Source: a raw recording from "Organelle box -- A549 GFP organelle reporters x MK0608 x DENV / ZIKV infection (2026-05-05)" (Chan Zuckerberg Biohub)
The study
Live A549 human lung adenocarcinoma cells, carrying one GFP organelle marker and one mCherry virus reporter per well, are imaged with or without dengue or Zika virus, and with MK0608 (an inhibitor of viral genome replication) or its solvent DMSO.

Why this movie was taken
It is one of many fields in a systematic collection, not chosen for what it shows. This well (F4) received Zika virus and DMSO, no drug; uninfected wells with DMSO or MK0608 are the comparison. Top left: GFP-TOMM20 (mitochondrial outer membrane). Top right: label-free phase, one plane. Bottom left: mCherry pAL17, a ZIKV translocation sensor; from general knowledge, such sensors sit in the endoplasmic reticulum and enter the nucleus once cut by the viral protease. Bottom right: merge, GFP green, mCherry magenta. Four frames, at 0, 6, 12 and 18 h after the first; filming began a few hours after virus was added, dose not given. Spinning-disk confocal, 0.353 µm per pixel. GFP is a maximum projection that may not span the cells' depth; gamma 0.7, bright parts may saturate; no bleaching, drift or focus correction. Cells can move, divide or detach unseen between frames.

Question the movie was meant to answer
Do the mitochondria, the sensor's location and the cells' appearance change over 18 h in the Zika-exposed well, and in which cells?

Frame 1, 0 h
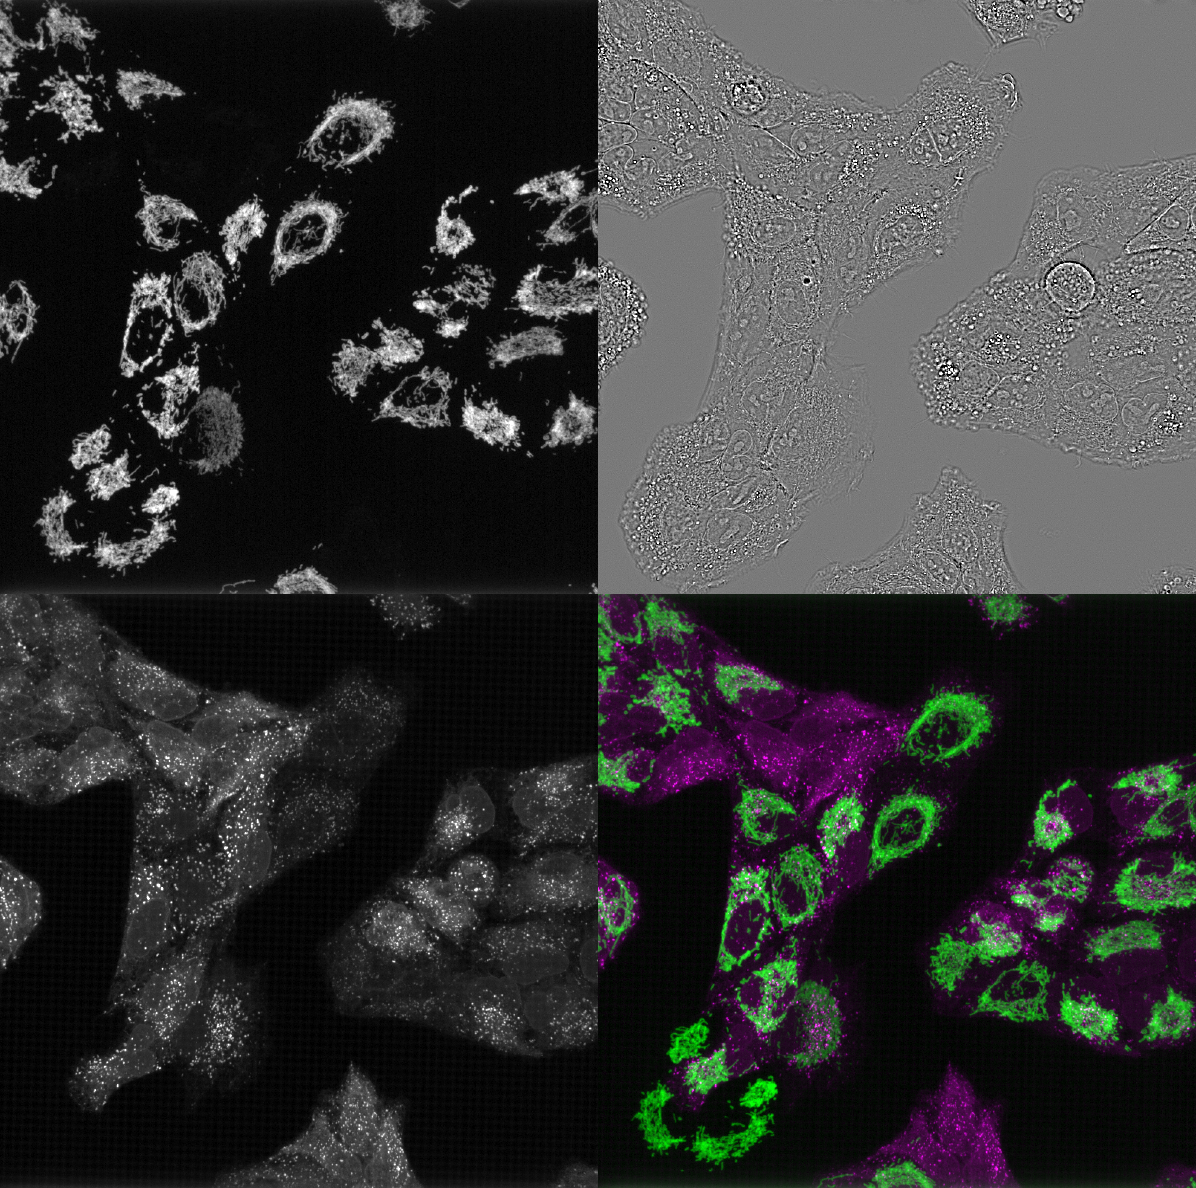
These A549 lung epithelial cells carry two reporters: GFP-TOMM20 on the mitochondrial outer membrane, and an mCherry sensor that should stay on the endoplasmic reticulum until the Zika protease NS2B-NS3 cuts it and frees its mCherry part to enter the nucleus. Zika translates and copies its RNA on ER membranes, so a nuclear shift would report viral protein production; in other studies flaviviruses also alter mitochondrial shape, lengthening or fragmenting it depending on context. Without drug, replication can proceed here.

At this early point the cells look largely healthy, spread flat in cohesive islands. Most mitochondria form threadlike networks around the nucleus. One cell in the lower part of the central island has dimmer, shorter, scattered mitochondria, perhaps from lower expression or a different state. The sensor is hazy and punctate in the cytoplasm; the puncta may be lysosomes or aggregates. Several nuclei show a smooth, moderate signal, but none stands out strongly, so cleavage is not evident, and some leak of sensor cannot be excluded. One rounded cell in the right-hand island could be dividing or detaching.

Reporter levels vary: cells in the lowest cluster have sensor but little GFP, while those at the central island's lower tip have the reverse. Cells with little sensor cannot be scored for infection.

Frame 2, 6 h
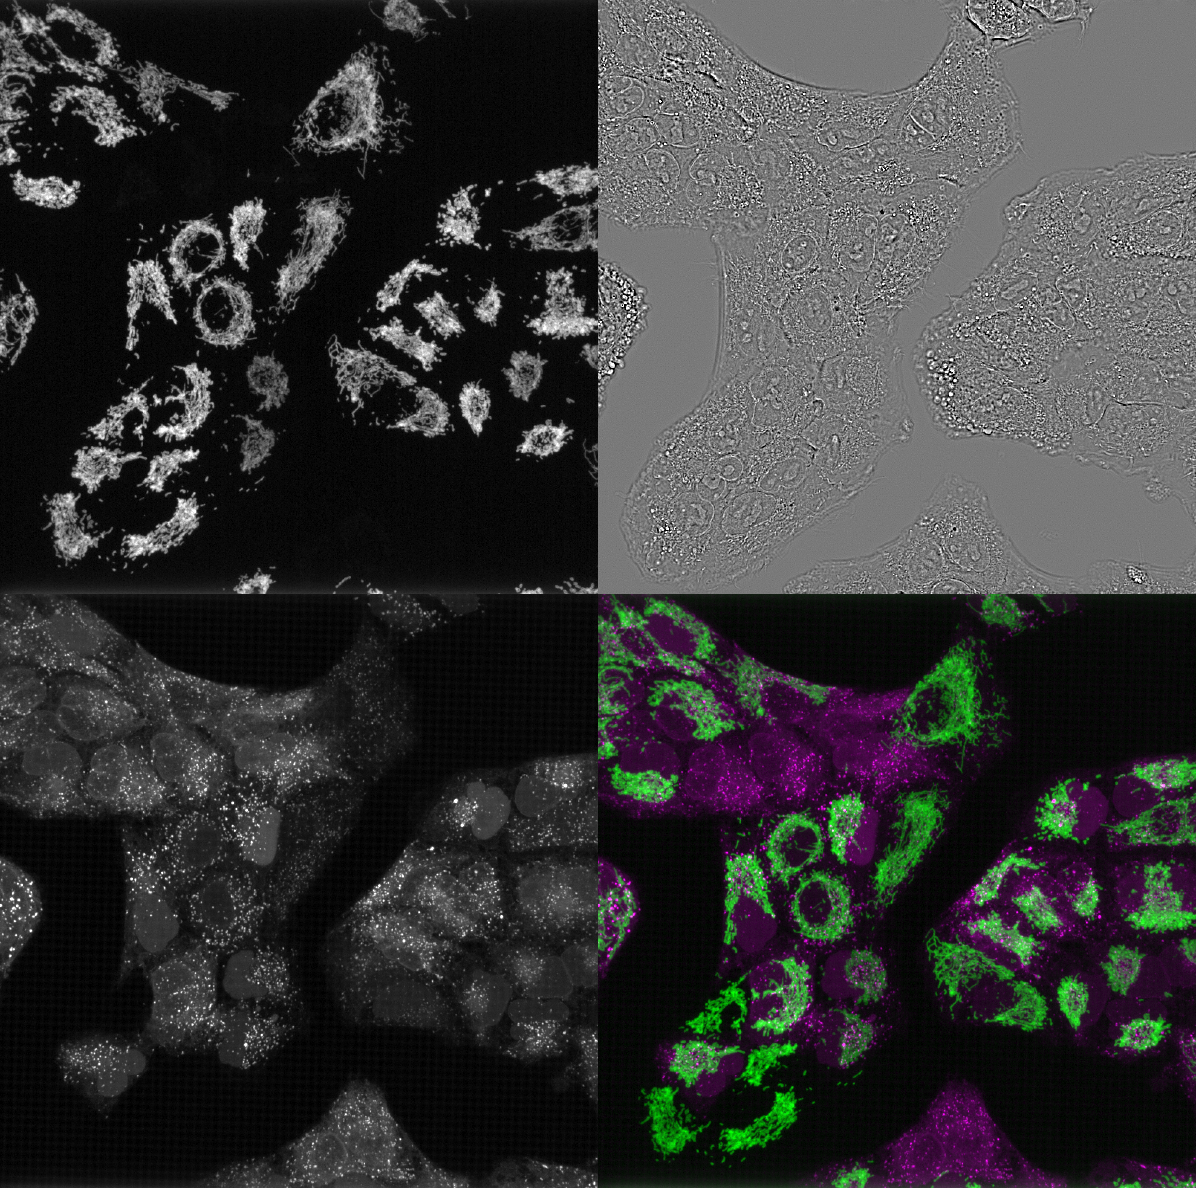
The infected well is probably beginning to show viral protease activity, but only in some cells. Sensor mCherry now fills several nuclei as smooth discs brighter than the surrounding cytoplasm, clearest in the central island and along the upper edge of the right-hand one; one central nucleus has nearly doubled its signal since 0 h. Two central neighbours with ring-shaped mitochondrial networks keep dark nuclei, so the sensor is still held outside. Faint nuclear signal, as at 0 h, is also seen in uninfected wells and is probably leak or signal from above and below the nucleus; the strong filling is not seen there.

Several cells with filled nuclei have their mitochondria gathered to one side of the nucleus. In infected A549 cells Zika replication membranes do cluster on one side of the nucleus [PMC13288479] and could crowd them there, but some were arranged this way already and uninfected cells can look the same. Most mitochondria remain threads or short rods, without wholesale fragmentation.

The cells are still proliferating: the dim-GFP cell is replaced by two equally dim ones, probably daughters, favouring low expression over damage. The rounded cell is gone, likely divided and respread. The large vesicles at the right-hand island's near edge were already there at 0 h, and uninfected cells carry similar patches, so they do not report infection.

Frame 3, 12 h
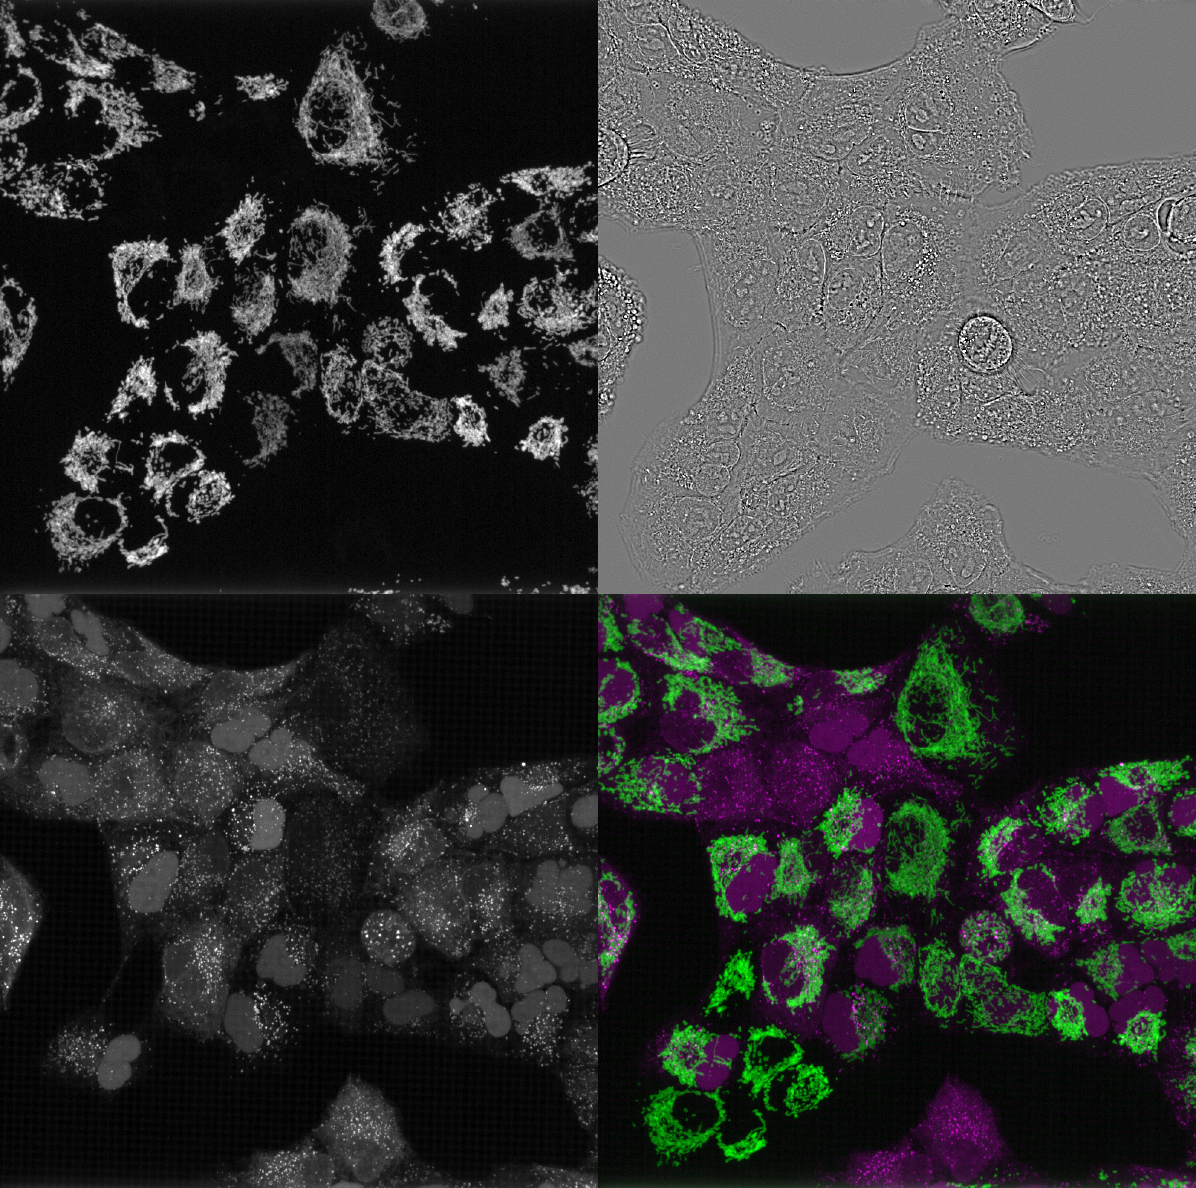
Zika protease activity has probably spread to many more cells. Smooth sensor mCherry now fills nuclei across both islands, about 18 standing out clearly against about five at 6 h, and nuclei already filled have gained roughly 40-70% more signal in two that can be followed. The uninfected wells, with or without MK0608, show no such wave of filled nuclei at the same time, so leak cannot explain it. Both dim-GFP cells, likely sisters, now have bright nuclei. Several cells, including the upper one in the lowest cluster, keep mainly hazy cytoplasmic sensor, so timing differs between cells.

Mitochondria are shortening in some cells. At the right-hand island's near edge, long threads have given way to short rods around moderately filled nuclei, whereas the low-sensor cell across the gap keeps a dense network. Virus-driven fission is possible, but short rods also occur in sensor-poor cells that cannot be scored.

The islands have met, so the cells still migrate and spread. A cell at the junction has rounded up with its sensor spread through the whole cell, no nuclear outline, and mitochondria that stay bright and discrete around a cleared centre. That fits mitosis, in which the nuclear envelope opens, better than death.

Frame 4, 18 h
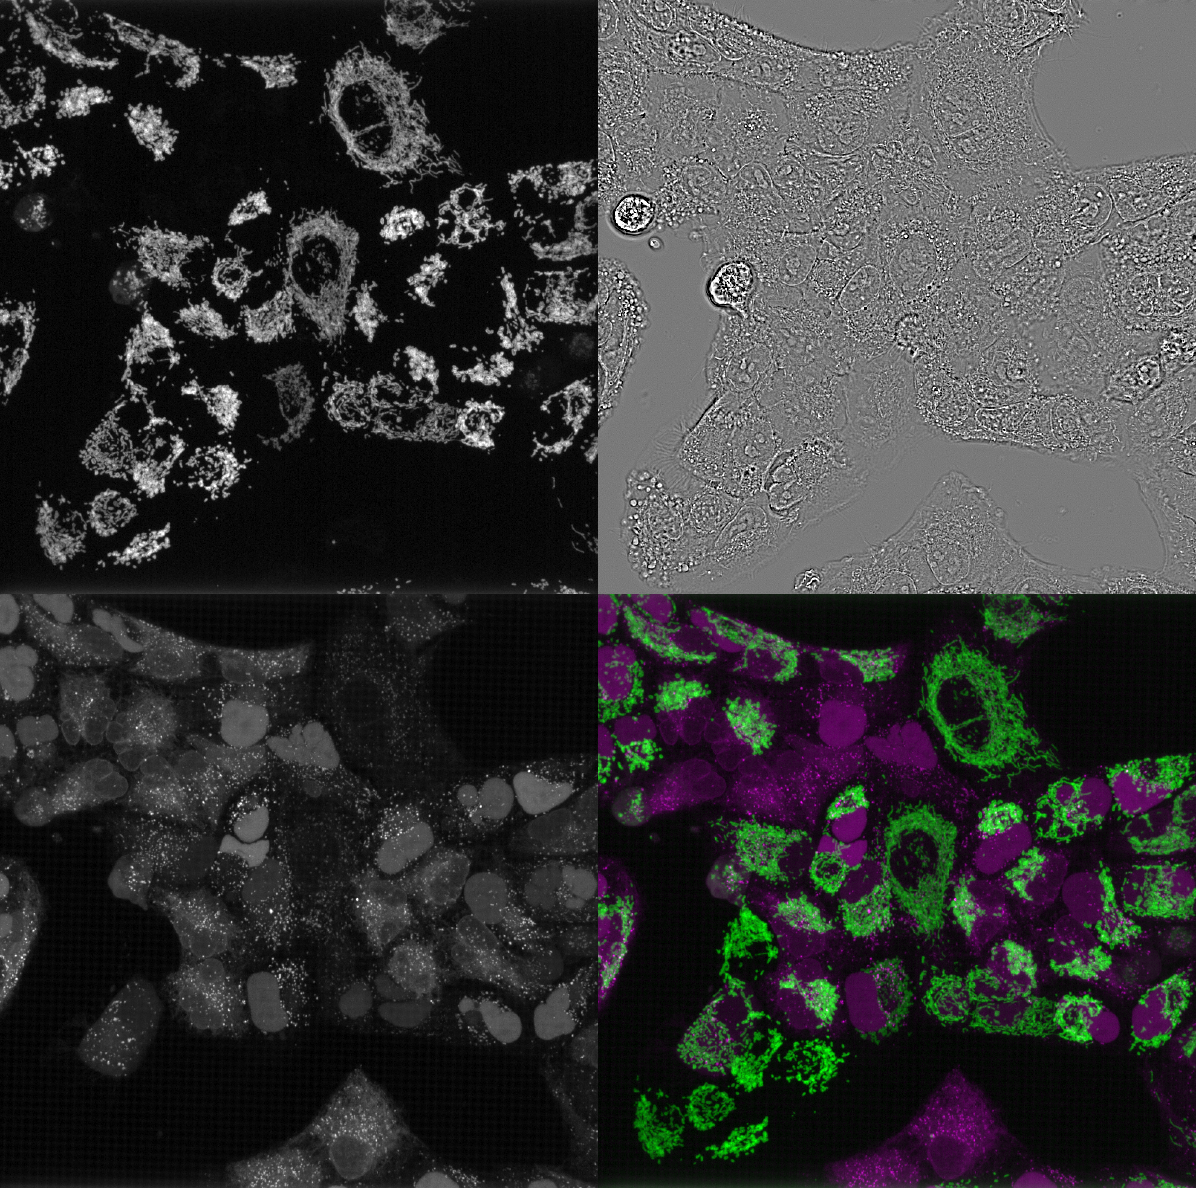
Zika-exposed cells have probably moved from viral protein production into death in a few cells, while the sensor response levels off. Sensor mCherry fills many nuclei, little more than at 12 h, but several cells in the upper left and the lowest cluster still hold it mainly outside the nucleus. Two cells at the central island's left edge are rounded and refractile, with dim, diffuse TOMM20 signal, suggesting death more than mitosis. The lower one lies where a spread cell had a brightly filled nucleus at 12 h; that nucleus is gone and sensor is smeared through the rounded body, so this is probably a sensor-positive cell dying. Two shrunken, granular bodies with the same faint TOMM20 haze lie in the right-hand island. The uninfected fields checked lack such cells, so death is probably linked to infection.

In several sensor-positive cells the mitochondria form short, compact clumps beside the nucleus. The two large low-sensor cells keep long threads, but sensor-free cells at the central island's lower tip also have shorter mitochondria, and clumps occur in uninfected cells. One right-hand cell has mitochondria looped around round gaps; the largest holds a sensor-filled nuclear lobe about 7 µm wide, so that one is nucleus, not a vacuole.

At the lower tip a sensor-bearing cell now has smooth sensor throughout its body instead of in a nucleus, perhaps after division or through a leaking nuclear envelope. One of the two dim-GFP sisters can no longer be identified. The rounded junction cell is gone, its fate unresolved.

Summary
Zika translates its polyprotein and copies its RNA on ER membranes. Its protease should cut the ER-held sensor, letting mCherry enter the nucleus. At 0 h the A549 cells were spread, mitochondria formed mostly perinuclear threads, and nuclear sensor was faint. By 6 h about five nuclei had clearly filled, while two central neighbours kept dark ones. By 12 h about 18 stood out across both islands, and two already filled gained a further 40-70%; by 18 h the number had levelled off at about 20. A second Zika field behaved alike, whereas uninfected fields showed none to three marginal nuclei at any time and no rise like it. Spread of detectable activity need not mean cell-to-cell infection; cells infected together may cross the detection threshold at different times.

Mitochondria shortened in some cells by 12 h, and by 18 h several sensor-positive cells held compact clumps beside the nucleus. At 18 h four cells, two at the left edge and two in the right-hand island, were rounded or shrunken with dim, diffuse TOMM20, suggesting death. Meanwhile the islands merged and cells probably divided, so infection did not simply halt the population.

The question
Largely yes for the sensor, partly for the rest. The sensor moves into nuclei in some cells at 6 h and many at 12-18 h; part of the upper left and the upper cell of the lowest cluster stay largely cytoplasmic even at 18 h. Its absence from uninfected wells, with DMSO or MK0608, ties this to Zika exposure, though no infected well with MK0608 was compared. Mitochondria change later and weakly: thread ends per length rise slightly in both Zika fields, but the values overlap those of uninfected fields, and sensor-free cells at the central island's lower tip shorten too. Zika fragments mitochondria in neural stem cells [PMC7785723], so a real effect is plausible but not shown here. Dying cells at 18 h were absent from the uninfected fields compared, and at least one probably had a filled nucleus before. Large vesicles are not a Zika sign: they were present at 0 h and are common in uninfected cells. Gaps of 6 h prevent tracking many cells.

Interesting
1. Several sensor-filled nuclei look bean-shaped, lobed or paired at 12-18 h, often with mitochondria beside the indentation. In infected A549 cells Zika replication membranes gather on one side of the nucleus inside a microtubule cage [PMC13288479], which might deform it. But the paired nuclei at the lower tip were already paired at 0 h, and binucleate cells occur uninfected. Moderate confidence in the shapes, low in the cause. Test with DNA, lamin and viral double-stranded RNA staining in infected and uninfected cells.

2. The probable dim-GFP sisters both have filled nuclei at 6 h and brighter ones at 12 h. Daughters may inherit similar viral loads or permissiveness. Low confidence from one pair with an unseen division; frequent imaging could compare sisters with unrelated neighbours.

3. A left-edge cell with a brightly filled nucleus at 12 h is probably the rounded cell with diffuse TOMM20 at 18 h. If so, strong protease activity may precede death by less than 6 h in some cells, while others with equally bright nuclei stay spread. Moderate confidence in the match. Frequent imaging with a death dye, with and without MK0608 on infected cells, would test it.

